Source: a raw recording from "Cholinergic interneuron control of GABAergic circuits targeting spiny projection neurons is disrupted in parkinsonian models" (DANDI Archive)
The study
Cholinergic interneurons release acetylcholine, which acts on GABAergic interneurons that regulate spiny projection neurons. The authors compare this circuit in healthy and parkinsonian-model mice.

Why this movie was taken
It is one of many repeated trials imaging electrically evoked acetylcholine release in control and model slices. It shows a control mouse (male, C57BL/6; mouse 2, slice 1, field 2, trial 1): striatum in a live 280 µm sagittal brain slice, two-photon imaging at 920 nm. GRAB-ACh3.0 is a membrane sensor that brightens on binding extracellular acetylcholine. Left: fluorescence, fixed contrast. Right: dF/F against the 3 s before the pulse, black -20%, white +150%. The field is a disc 50 µm across (0.13 µm per displayed pixel); corners and central dot are unscanned. 217 frames cover 0-11.1 s, about 51 ms apart. One electrical pulse is logged at 4.95 s, from a bipolar electrode outside the field. Three-frame smoothing slightly blurs timing, and heavier spatial smoothing on the right hides fine detail. Flicker is photon noise; motion and bleaching are uncorrected. No drug is named in the caption. Orientation may be rotated or mirrored.

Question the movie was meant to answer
Does extracellular acetylcholine signal change around a single electrical pulse in control striatum and, if so, when, where and by how much?

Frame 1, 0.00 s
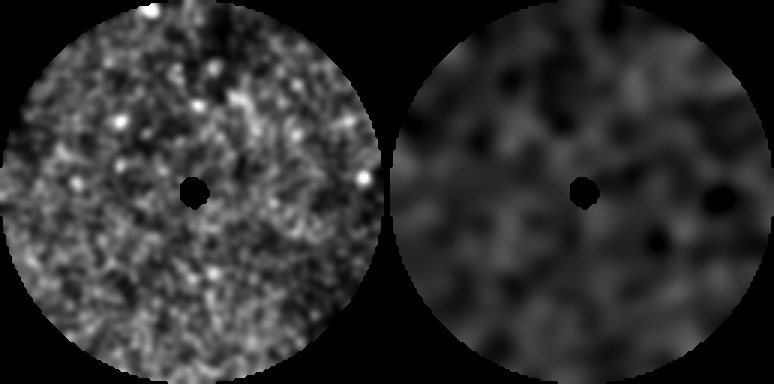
Cholinergic interneurons make up only about 1-2% of striatal neurons, but their dense axons supply most of the acetylcholine here (PMC11653618, PMC6587740). In slices they usually fire spontaneously, and acetylcholinesterase rapidly clears what they release. The acetylcholine acts on nicotinic receptors, including those on GABAergic interneurons that inhibit spiny projection neurons, and on muscarinic receptors. GRAB-ACh3.0, built on a muscarinic receptor scaffold, sits in the membrane and reports acetylcholine arriving outside the cell, so it reads the balance between release and clearance rather than spikes. The coming pulse should excite cholinergic axons directly, testing how much transmitter one near-synchronous volley releases.

The tissue is now in its unstimulated state, almost 5 s before the pulse. Sensor-bearing membrane fills the field as fine-grained neuropil, probably a tangle of thin processes too small to resolve. Dimmer patches near the edges may be cell bodies, vessels or poorly expressing tissue, and the few bright puncta may be sensor-rich membrane or autofluorescent material. The neuropil starts about 8% above its dF/F reference, evenly across the field, with weak mottling that photon noise can explain, so no local release site stands out. That offset could mean unbleached sensor at the start of laser exposure or slightly higher tonic acetylcholine; one frame cannot say which.

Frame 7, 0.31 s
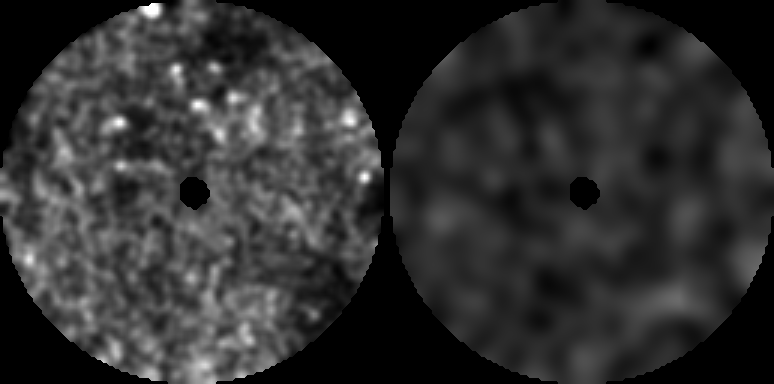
Acetylcholine release and clearance stay in apparent balance: over these 0.3 s the sensor shows no field-wide rise or fall, holding about 8-9% above its dF/F reference. Small patches brighten slightly and fade within about two to four frames in different places. Photon noise spread by the three-frame smoothing would do the same, so they cannot be counted as spontaneous release. Single interneuron spikes may still be releasing acetylcholine here, but if so, each release is probably too small, brief or local to stand out in one trial.

What does persist is anatomy. Several bright puncta and the dim areas near the edges keep their positions, so they are real structures in tissue that is holding still, while much of the finer grain reshuffles as noise. The puncta show no sustained brightening, so nothing yet marks them as release sites rather than sensor-rich membrane or autofluorescent material.

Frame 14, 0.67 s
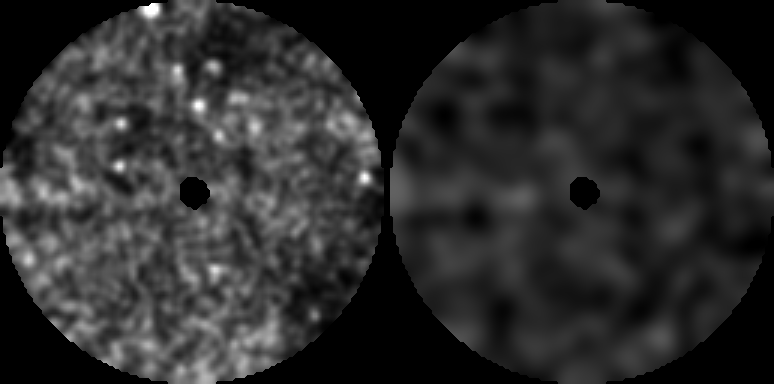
The sensor now steps down across the whole field, from about 8% to 4% above its reference, mostly between 0.5 and 0.6 s. Dim, ordinary and bright tissue lose about the same few percent together. A fall in tonic acetylcholine could do this if many interneurons paused at once, but a small change in excitation or focus on top of early bleaching is at least as likely. A faint dF/F patch near the field's edge loses its contrast within about 0.1-0.2 s, while other weak patches come and go elsewhere. None spreads outward or returns to the same place, so nothing here separates a spontaneous release event from noise.

Several puncta and the dim areas keep their places, so there is little sideways drift, but a few puncta fade and a short thread-like structure beside one dim area breaks up, leaving a punctum at one end. The general dimming is too small to account for this; photon noise or a slight focus shift through thin membranes is more likely.

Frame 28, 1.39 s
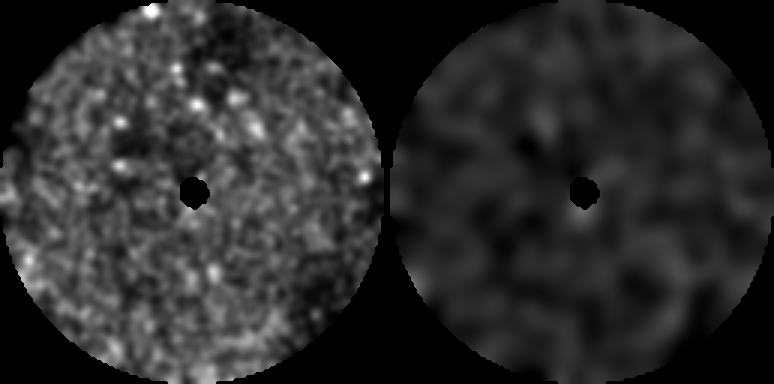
Acetylcholine supply and removal still appear nearly matched: over these 0.7 s the sensor sinks by only about 1-2% across the field, slowly enough for bleaching, and no patch of neuropil builds a lasting rise. The strongest local changes go in both directions. A patch a few micrometres wide near the field's centre dips at 1.28 s and is back near baseline by 1.39 s, when a small bright spot appears beside the unscanned centre. A pause in interneuron firing could lower acetylcholine, but overlapping axons would probably spread that fall more widely. Brief dips as well as rises, in changing places, fit photon noise better than discrete release.

Several puncta dim and brighten again in place, including one beside a dim area that is weak around 1.13-1.28 s and clear at 1.39 s. This recovery favours noise or slight reversible focus jitter over the steady focus shift that the earlier fading might have suggested.

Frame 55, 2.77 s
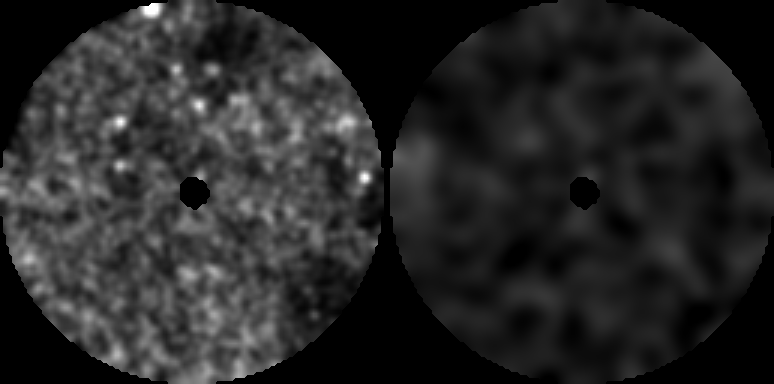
The sensor keeps drifting down over another 1.4 s, from about 3-4% above its reference to about zero, with no patch of neuropil developing a sustained rise. The decline since the start slows as it goes. Bleaching of an initially fresh sensor population would do this; a gradual fall in tonic acetylcholine could look the same in the field average. In other slice work, cholinergic interneurons fire at about 2-2.5 spikes per second (PMC4801847), so some probably fired here. Overlapping release from many axons could blend into a steady tone that dF/F hides.

The small bright spot beside the unscanned centre at 1.39 s has lost its focus by 1.64 s, and a weak patch at the field's edge at 2.77 s is no stronger than earlier mottling. Neither exceeds the patch-to-patch flicker seen in every frame, so noise explains them as well as release.

From about 1.95 s, frames fall inside the dF/F reference window, so an average near zero is partly built in and does not show that the baseline is flat. Most bright puncta hold their positions.

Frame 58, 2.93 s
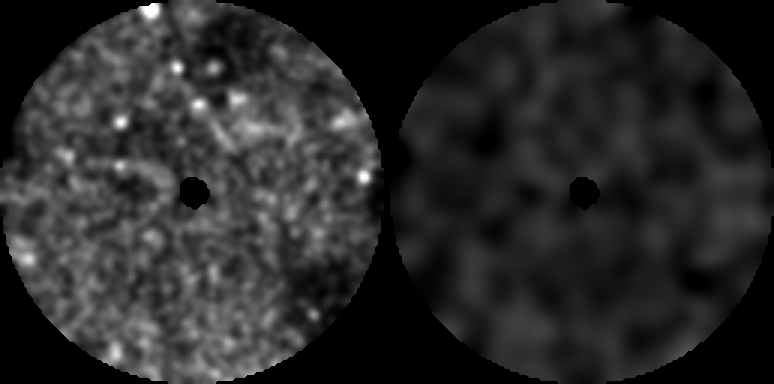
Acetylcholine release and clearance still look balanced, but the plane of tissue being sampled has probably shifted slightly. By 2.88 s, and more clearly at 2.93 s, a curved process roughly 10 µm long emerges beside the unscanned centre, and a shorter oblique one emerges near another punctum. Several puncta sharpen, and dark gaps near the dim area deepen. Released acetylcholine should brighten sensor membrane across a neighbourhood, yet dF/F shows only changing, weak mottling. Structures gaining contrast together without a broad rise fit a focus shift of perhaps a micrometre or less better than release, although the smoothing in dF/F could hide a change confined to one thin process.

This strengthens the case for focus jitter, which earlier notes left level with noise. Some puncta lie on or beside these threads, so they may be swellings along thin axons or dendrites; that alone does not make them release sites.

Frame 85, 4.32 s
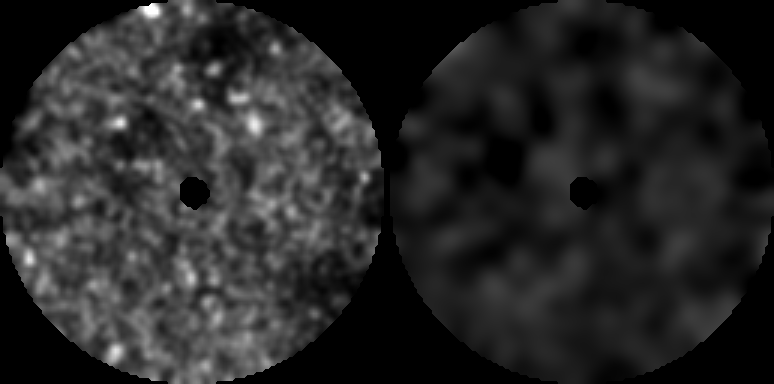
Acetylcholine release and clearance stay in steady balance up to about 0.6 s before the pulse, with no field-wide or lasting local sensor rise. Weak patches of neuropil brighten in new places and are lost by the next view, 0.2-0.26 s later. The deepest dip, a few micrometres wide at 4.32 s, lies near the curved process seen at 2.93 s. Noise or slight focus change there is likelier than a local fall in acetylcholine, because surrounding neuropil does not dim with it.

That process has lost its continuous outline by 3.19 s, so the plane shift proposed at 2.93 s was brief at most, and chance noise may have helped draw the curve. A short row of puncta recurs along part of its path, suggesting some real structure.

In other striatal work, muscarinic autoreceptors restrain cholinergic terminals. Ongoing acetylcholine may therefore already limit what the pulse can release, but this baseline cannot show that.

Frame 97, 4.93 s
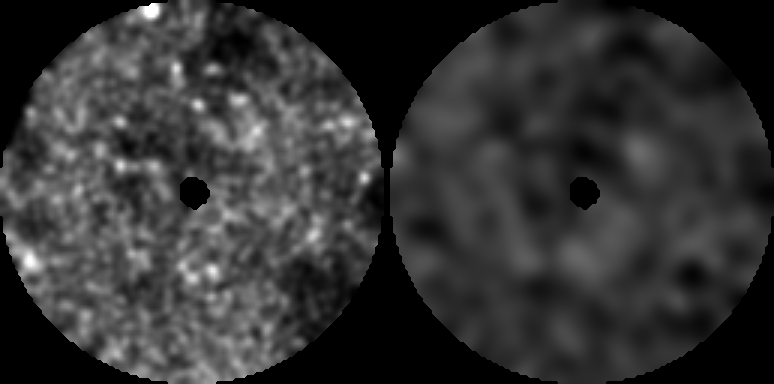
Acetylcholine release has probably just begun, recruited by the pulse. From 4.42 to 4.83 s, release and clearance still look balanced, with only changing mottling. At 4.93 s the sensor rises across most of the neuropil, by very roughly 10-20%, with some patches higher. Unlike the earlier flicker, this brightening appears in widely separated regions at once, and the raw fluorescence lifts slightly too.

The label precedes the logged pulse by about 20 ms, but the scan lasts about 51 ms and three-frame smoothing can mix in the next frame. The apparent early start is therefore no evidence for release before the pulse.

The pulse probably triggers spikes in many cholinergic axons, letting calcium into their varicosities and driving vesicle fusion within milliseconds. Such dense, overlapping axons would explain a broad onset without one spreading source. The unevenness is still comparable to noise, so it does not identify release sites. A brief field-wide intensity change remains possible until the rise persists.

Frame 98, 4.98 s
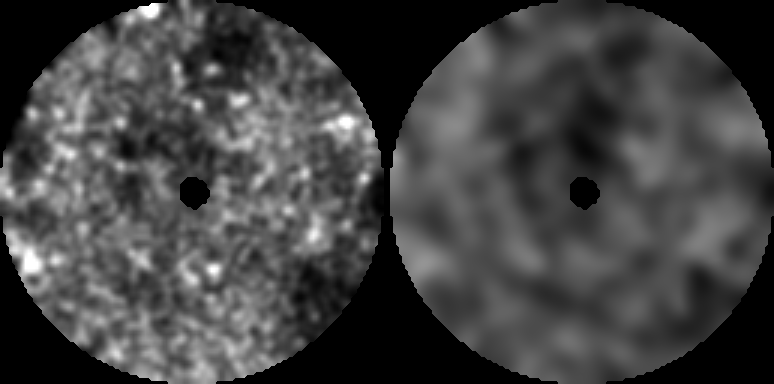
Acetylcholine is now accumulating faster than acetylcholinesterase removes it: the sensor's rise over neuropil roughly doubles within one frame, to about 30-40% across much of the field and perhaps 60-70% in the strongest patches. The raw fluorescence brightens too. This growth makes the brief intensity fluctuation left open at 4.93 s unlikely and supports evoked release.

Vesicle fusion probably lasts only milliseconds after the axons fire, so the continuing climb likely reflects acetylcholine spreading and binding GRAB-ACh3.0, stretched by the three-frame smoothing. No front crosses the field. Axonal spikes would cover 50 µm in well under a millisecond, so many varicosities would appear to release together at this frame rate.

The rise is uneven. Neuropil on both flanks brightens most, while a zone beside the unscanned centre stays near baseline. That zone could hold fewer active varicosities, but noise or slight focus change could also hide a rise there.

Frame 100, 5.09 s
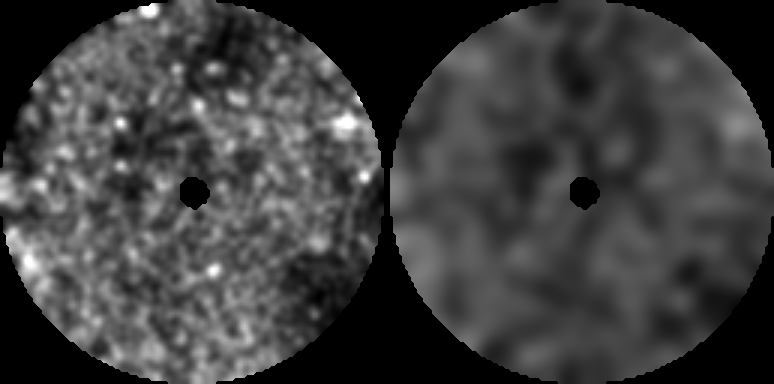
The sensor crests at 5.04 s, about 34% above its reference across the field, then eases to 25% by 5.09 s, so acetylcholine release has probably passed its peak and clearance now begins to win. The rise has already lasted several frames, which supports evoked release. Most bright puncta hardly brighten while the neuropil around them rises by a third, so stray light or a detector artefact, which would lift everything, is unlikely. Those puncta are therefore probably autofluorescent or otherwise unresponsive material rather than release sites.

A single volley probably gives brief vesicle fusion, after which acetylcholinesterase and diffusion lower free acetylcholine.

The low zone beside the unscanned centre shifts, filling slightly on one side and staying near or below baseline on the other; overall it rises less than half as much as the field. This tissue is dimmer and set with unresponsive puncta, so it may be a cell body or other structure with little sensor, or hold fewer active varicosities. One neuropil patch by a bright punctum on a flank is strongest, above 80% at 5.04 s. That punctum does brighten, so sensor-rich membrane close to active varicosities is a reasonable guess.

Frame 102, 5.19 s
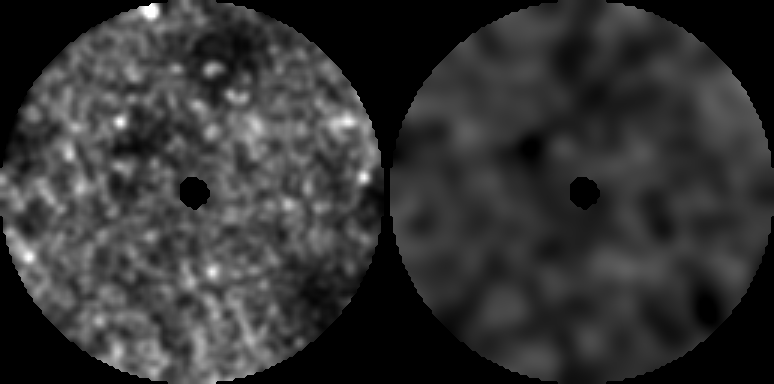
Acetylcholine clearance now clearly outpaces release: the sensor's rise falls across the whole neuropil, from about 25% at 5.09 s to 16% at 5.14 s and 13% at 5.19 s, and the raw fluorescence dims too. The steady fall fits one short burst of vesicle fusion, followed by acetylcholinesterase breakdown and diffusion. In other striatal slices, a compound that inhibits acetylcholinesterase lengthens the half-life of this sensor's evoked signal (PMC13449880), so the enzyme helps set this fall. Most areas fade together, with no front retreating, so removal is probably local throughout the neuropil.

The sensor loses about half its rise within 0.1 s. Sensor unbinding can only slow the visible fall, so free acetylcholine has probably dropped at least this fast.

The strong patch by the flank punctum mostly fades. The low-responding tissue beside the unscanned centre remains low on one side, and the neuropil that brightened most tends to stay brightest, so part of the unevenness is real tissue difference. Small spots below baseline lie in dim tissue, where low baseline fluorescence exaggerates noise, so they need not mean acetylcholine loss.

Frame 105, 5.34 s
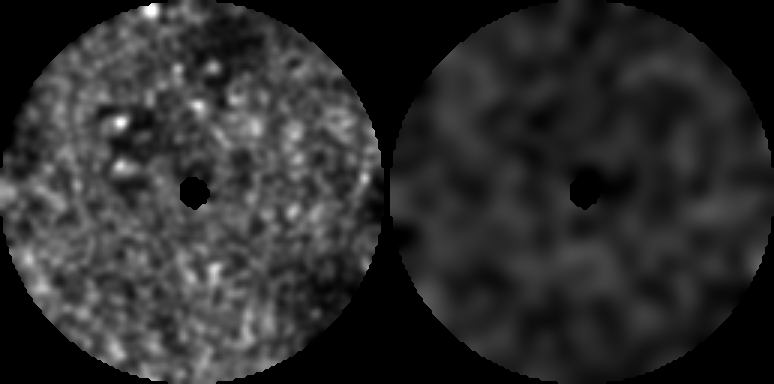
Acetylcholine clearance is nearing completion, and the fall is slowing. The sensor's rise slips from perhaps 10-15% at 5.19 s to about 5-10% by 5.34 s, a smaller drop over 0.15 s than in the 0.1 s before. This flattening fits acetylcholinesterase removing most of the released transmitter early, with a weak tail from slow sensor unbinding, residual acetylcholine or resumed spontaneous release. One trial cannot separate these. No renewed rise suggests a second volley.

Around the dim area, puncta sharpen and dark gaps deepen from 5.29 s, as at 2.93 s, so the plane has probably shifted slightly again. The earlier shift caused no field-wide dimming, so focus alone is unlikely to explain this decay.

Beside the unscanned centre, a patch a few micrometres wide sinks below baseline by 5.34 s as its raw fluorescence darkens. Pulse-triggered pausing of interneurons could lower tonic acetylcholine, but such a confined dip beside the scan's edge fits focus change or noise better.

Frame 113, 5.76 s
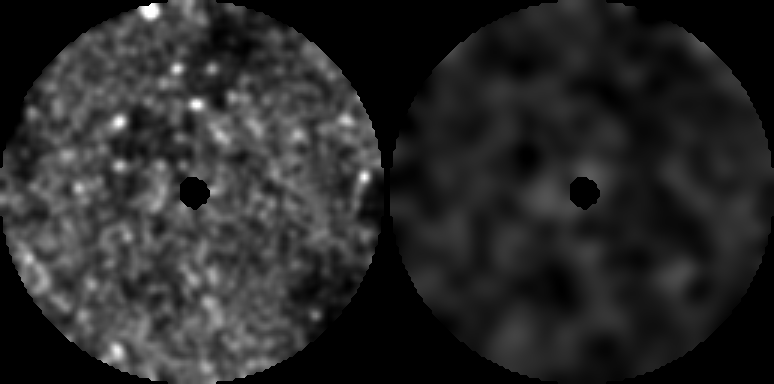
Acetylcholine returns to its pre-pulse balance between release and clearance, but with a short tail. The sensor's remaining rise of about 5% at 5.34 s flattens at roughly 2% from 5.45 to 5.60 s, then reaches its reference level by 5.76 s. Recovery about 0.8 s after the pulse fits one brief volley whose transmitter is mostly cleared within 0.4 s by acetylcholinesterase and diffusion, leaving a little bound sensor or residual acetylcholine to disappear more slowly. Resumed spontaneous firing is not needed to explain so weak a tail.

A post-pulse pause in interneuron firing could pull tonic acetylcholine below baseline, but no clear field-wide undershoot appears; one of a percent or two would be lost in the flicker and slow baseline drift.

The dip beside the unscanned centre weakens by 5.50 s and is gone by 5.55 s, while the dark gaps around the dim area soften. This supports focus change or noise. A patch beside the centre brightens at 5.70-5.76 s, but is too brief so far to count as renewed release.

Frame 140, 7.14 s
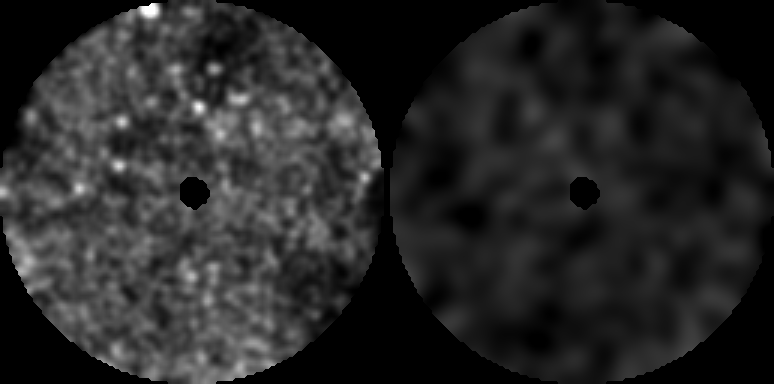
The sensor slips about 3% below its reference by 6.1 s and then holds there, so acetylcholine release and clearance look balanced again for most of the next 1.4 s. A drop this small and lasting fits continued slow bleaching better than a brief firing pause, although a slight loss of tonic acetylcholine cannot be excluded. The patch beside the unscanned centre is gone by 5.96 s, so it was not sustained renewed release. Later bright and dark patches change place from one view to the next, 0.2-0.26 s apart, as they did before the pulse.

In other striatal work, cholinergic interneurons can pause after synchronous activation and then fire a rebound (PMC6587740). After a single evoked spike in slices, the silent gap is about 0.6 s against a usual interval of 0.46 s (PMC12187130), so the extra loss of release may be slight. No transient trough or second rise appears here.

Some puncta fade and one near a dim area recovers by 6.68 s, while surrounding neuropil holds steady, again favouring noise or focus jitter. A short oblique process recurs around 5.96-6.68 s, so it is probably a real neurite, though not evidently a release site.

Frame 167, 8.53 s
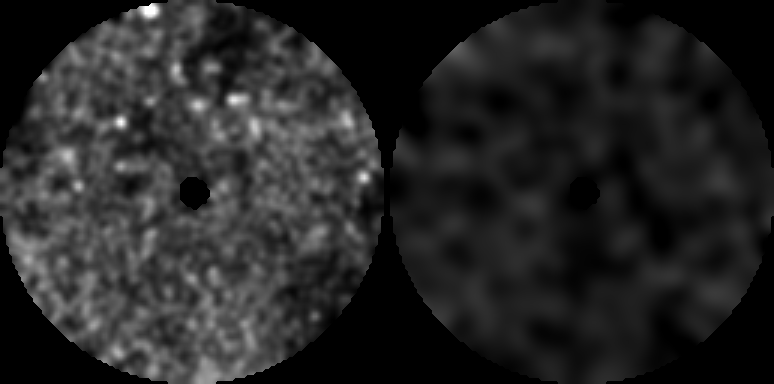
Acetylcholine release and clearance remain balanced out to about 3.6 s after the pulse, with no delayed second wave. The sensor sits about 3-5% below its reference throughout, with no distinct trough, so slow bleaching explains it better than a fall in tone. In other striatal work, released dopamine can slow cholinergic interneurons through D2 receptors, followed by delayed excitation 0.4-0.6 s after stimulation (PMC6587740). Any such slowing here is too small, too brief or too uneven across cells to show.

Local changes still do not last. A patch of neuropil beside the unscanned centre brightens at 8.07 s and is lost by 8.32 s, while dips nearby change place. One punctum near the field's edge is clearer from 7.40 to 8.32 s than at 7.14 s, but its neighbourhood does not rise with it. A small focus change is therefore likelier than local release, which should also reach nearby membrane.

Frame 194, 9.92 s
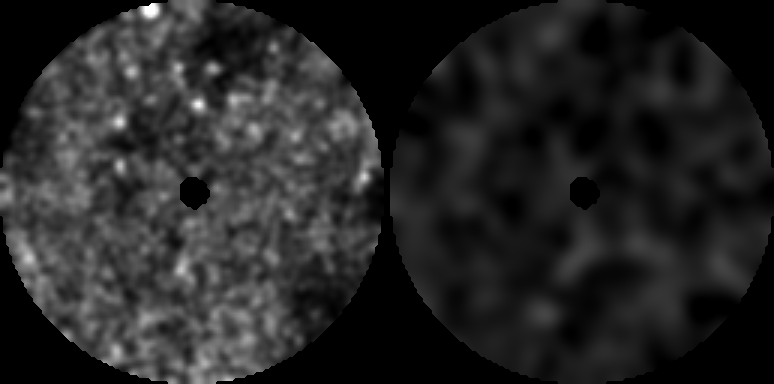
Acetylcholine release and clearance stay in balance to almost 5 s after the pulse: the sensor wavers between about 2 and 5% below its reference with no step or wave, so this volley left no visible lasting change in tone. That need not mean the terminals have fully recovered. In other work, muscarinic autoreceptors inhibit the calcium channels that drive release (PMC6587740), so a second pulse might still release less acetylcholine, and a resting signal cannot reveal that depression.

Local changes remain brief. A patch of neuropil beside the unscanned centre brightens at 8.99 s and is gone by 9.25 s. A weak branching band several micrometres long appears nearby at 9.92 s, only faintly hinted at 9.66 s; a thin neurite entering focus or smoothed noise is likelier than release along one process. One punctum by a dim area dims at 9.46 s and recovers by 9.66 s without its surroundings following, again favouring noise or focus jitter. The slight darkening at 8.53 s does not deepen, so bleaching has become slow.

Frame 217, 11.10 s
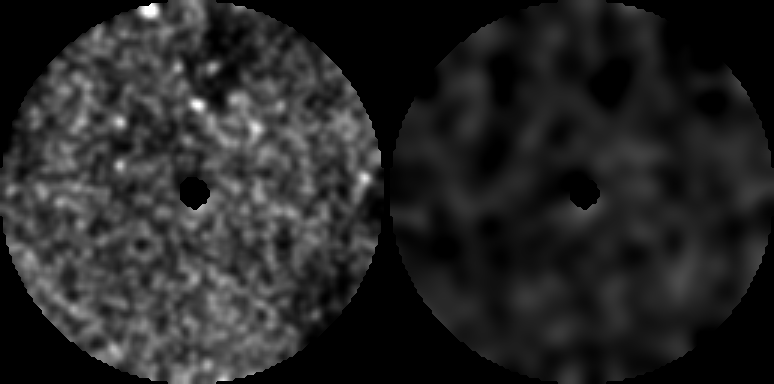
Acetylcholine release and clearance stay in balance to the end of the trial, about 6 s after the pulse, with the sensor holding about 3% below its reference and no delayed wave. The weak branching band seen at 9.92 s is gone by 10.12 s, so it was not sustained release along a neurite. A bright spot beside the unscanned centre at 11.10 s is absent at 10.89 s and cannot be followed further, so it is no firmer than earlier flicker.

Across the trial, two changes stand above noise. One is a broad rise at the pulse, peaking near 34%, halved within about 0.1 s of its peak and gone by roughly 0.8 s. Evoked release from many cholinergic axons followed by acetylcholinesterase clearance explains it best. The other is a slow loss of about 10% of the fluorescence, most of it in the first 2-3 s. Bright puncta that barely respond to the pulse dim with it, so bleaching explains it better than falling acetylcholine. Averaged repeats, and trials with action potentials blocked, would test whether the pulse response depends on spikes.

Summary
Striatal cholinergic interneurons release acetylcholine from dense, overlapping axons, and acetylcholinesterase and diffusion remove it. GRAB-ACh3.0 in the neuropil membrane reports the balance, filtered by the sensor's own binding and unbinding. Before the pulse no release event stood out, but the whole field dimmed from about 8% above its dF/F reference to about zero within 2-3 s, then reached about 3% below it by 6 s. Bright puncta that barely respond to the pulse dimmed too, so bleaching is the likeliest cause; tonic acetylcholine could still be hidden in the baseline. The pulse logged at 4.95 s probably fired many cholinergic axons together. The sensor rose across most of the neuropil at 4.93 s, an apparent early start that scan time and three-frame smoothing can explain, and peaked near 34% at 5.04 s without a travelling front. It fell to 13% by 5.19 s and 5% by 5.34 s, lingered near 2% to 5.6 s, and reached its reference by about 5.76 s. This fits one brief volley followed by clearance. No second wave or distinct trough appeared up to 11.10 s. Brief flickers of puncta and threads fit noise or slight focus shifts.

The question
Yes, the acetylcholine signal rises around the pulse. The movie answers "when" and "how much" fairly clearly, but "where" only partly. Sensor fluorescence is at 0.3% at 4.83 s, about 13% at 4.93 s, 31% at 4.98 s, 34% at 5.04 s and 25% at 5.09 s, with patches above 80%. All parts of the field rise within the same frame or two, yet some rise more than others and no release site can be identified. Onset is uncertain by about a frame or two. Other control recordings peak at about 13-61% with similar timing, so this trial is within their range. Bright puncta hardly rise, which argues against a light or detector artefact. A single trial cannot prove dependence on action potentials or convert dF/F to concentration.

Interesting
1. The sensor lost half its peak rise in about 0.1 s, then faded over the next 0.6 s. Three other control recordings halve in about 0.15-0.17 s, so the speed is not a one-off artefact or focus change. Free acetylcholine probably fell at least this fast. Confidence is high for the fall, moderate for the cause. An acetylcholinesterase inhibitor should slow it, as in other slices (PMC13449880); faster scanning and a binding-dead sensor would complete the test.

2. Neuropil on both flanks rose most, while a dim zone beside the unscanned centre rose less than half as much as the field. The pattern partly repeats in later, separate frames, beyond what noise gives. Uneven sensor, a cell body or uneven active varicosities could produce it. Confidence is moderate that the unevenness is real, low about its cause. Average repeats of this field, then label cholinergic axons and compare their positions.

3. No undershoot or rebound larger than about 1-2% followed the pulse once slow dimming is allowed for, although cholinergic interneurons can pause and rebound in other work (PMC6587740). Pauses may be absent, unsynchronised or too slight: after one evoked spike the gap is only modestly longer than a normal interval (PMC12187130). Confidence is moderate that no large change occurred, low about firing. Record interneuron spikes during imaging, and use a muscarinic antagonist to reveal tonic acetylcholine on the sensor.

